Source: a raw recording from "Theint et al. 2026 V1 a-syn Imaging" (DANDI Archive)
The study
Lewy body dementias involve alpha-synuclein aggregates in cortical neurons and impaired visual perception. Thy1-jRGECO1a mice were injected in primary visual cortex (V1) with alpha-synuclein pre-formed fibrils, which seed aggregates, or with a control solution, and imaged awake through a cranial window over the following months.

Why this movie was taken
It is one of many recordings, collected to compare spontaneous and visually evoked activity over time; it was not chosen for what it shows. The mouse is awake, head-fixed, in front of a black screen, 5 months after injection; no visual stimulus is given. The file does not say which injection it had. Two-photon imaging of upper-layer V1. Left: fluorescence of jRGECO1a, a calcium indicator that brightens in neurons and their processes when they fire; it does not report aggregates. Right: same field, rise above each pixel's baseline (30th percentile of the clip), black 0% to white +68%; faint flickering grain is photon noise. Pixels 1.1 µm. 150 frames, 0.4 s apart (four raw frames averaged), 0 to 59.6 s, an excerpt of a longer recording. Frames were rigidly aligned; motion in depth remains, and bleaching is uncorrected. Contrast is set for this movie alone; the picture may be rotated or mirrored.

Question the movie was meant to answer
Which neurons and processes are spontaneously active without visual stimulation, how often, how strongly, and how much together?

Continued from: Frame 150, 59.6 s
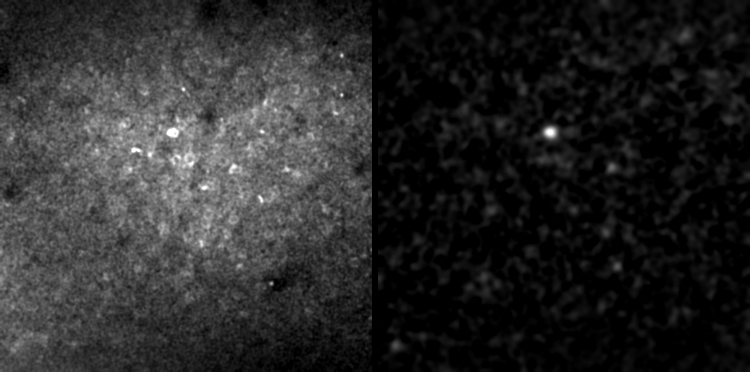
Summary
Pyramidal neurons in upper-layer V1 fired sparsely, in brief, staggered bursts on a fluctuating neuropil background. Spikes admit calcium, which brightens jRGECO1a; this indicator decays within a few tenths of a second, so bursts can fade within one or two frames and longer signals imply continued spiking. An upper-right neuron was active from 0 to 8 s and again, most strongly, at 25.6–27.6 s. A central neuron peaked at 8.0 s, and an upper neuron reached or neared the ceiling at 3.2, 6.8, 19.6 and 39.2–39.6 s. The gap-side neuron fired throughout, with ceiling-level bursts at 2.4, 14.4, 16.8–17.2, 19.6–20.0, 48.4–49.2, 54.8 and 59.2–59.6 s. Broader rises, with several somata joining, came near 1.6, 11.6, 16.8, 19.6 and 48.8 s, with a large neuropil rise at 26.0 s and weaker ones later. Between them the whole field dipped briefly, at 0–0.8, 14.0, 17.6–18.0 (deepest, about 16% below the median), 28.4, 32.0 and 52.4–53.6 s. Recurrent circuits, thalamic input or arousal could supply this drive, but none was measured. The set of cell bodies in focus shifted clearly near 1.2–8 s and 26–28 s; smaller movement remained elsewhere.

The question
The movie answers this partly. The most active cell was the gap-side neuron, with about 14 rises of at least +40% in 60 s, roughly 1–10 s apart. The upper neuron made about six such rises, and the right-flank soma, the neuron below and right of centre and the one dominating at 11.6–12.4 s four to six each; most other somata appeared once or twice. The strongest transients passed the +68% ceiling and at least doubled resting fluorescence, as in the upper neuron at 6.8 s; most were far weaker. Co-activity was real but loose: selected somata correlated weakly (mean about 0.14, more than after shifting them in time), and most of this disappeared once the shared neuropil signal was removed. Individual processes were not reliably resolved. Depth motion, missed single spikes and saturation prevent exact rates, and the injection remains unknown.

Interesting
1. The gap-side neuron and its lower neighbour brightened together at 54.4 and 58.8 s, then diverged. Over the clip they correlated more than time-shifted controls (about 0.5), but the neighbour also fired without it at 13.2 s. Shared input or a connection could explain this. Confidence is low to moderate. Longer recordings, then paired patch-clamp or single-cell optogenetic stimulation, would test it.

2. Neuropil rose and fell almost uniformly across the field while the leading somata changed, and strong bursts could occur with little neuropil rise (59.6 s). Resting puncta did not follow these changes, so they are not simply changes in excitation light. In other V1 recordings neuropil fluctuations are coherent over at least 200 µm and are largely filtered out in single-cell output (PMC5519560). Global drive may raise excitability while local circuits select which cells fire. Confidence is low to moderate, because small depth changes accompanied some rises and dips. Volumetric imaging with a calcium-insensitive reference label, plus pupil and running measurements, would separate state from motion.

3. A few neurons supplied much of the firing; the gap-side neuron alone returned about 14 times. In another mouse study, fibril-seeded pathology raised spontaneous activity and synchrony in layer 2/3 of somatosensory cortex (PMC8643497), but healthy cortex also has very active cells, so this says nothing about this mouse's injection. Its filled look at its peaks is display saturation, since its soma is ring-shaped before and after (48.0, 49.6 s), and nuclear filling was not seen in these mouse lines (PMC6181368). Confidence that it is a repeat firer is high; that it is abnormal, very low. Following the same cells over months in both injection groups, with post-mortem labelling of aggregates, would decide.

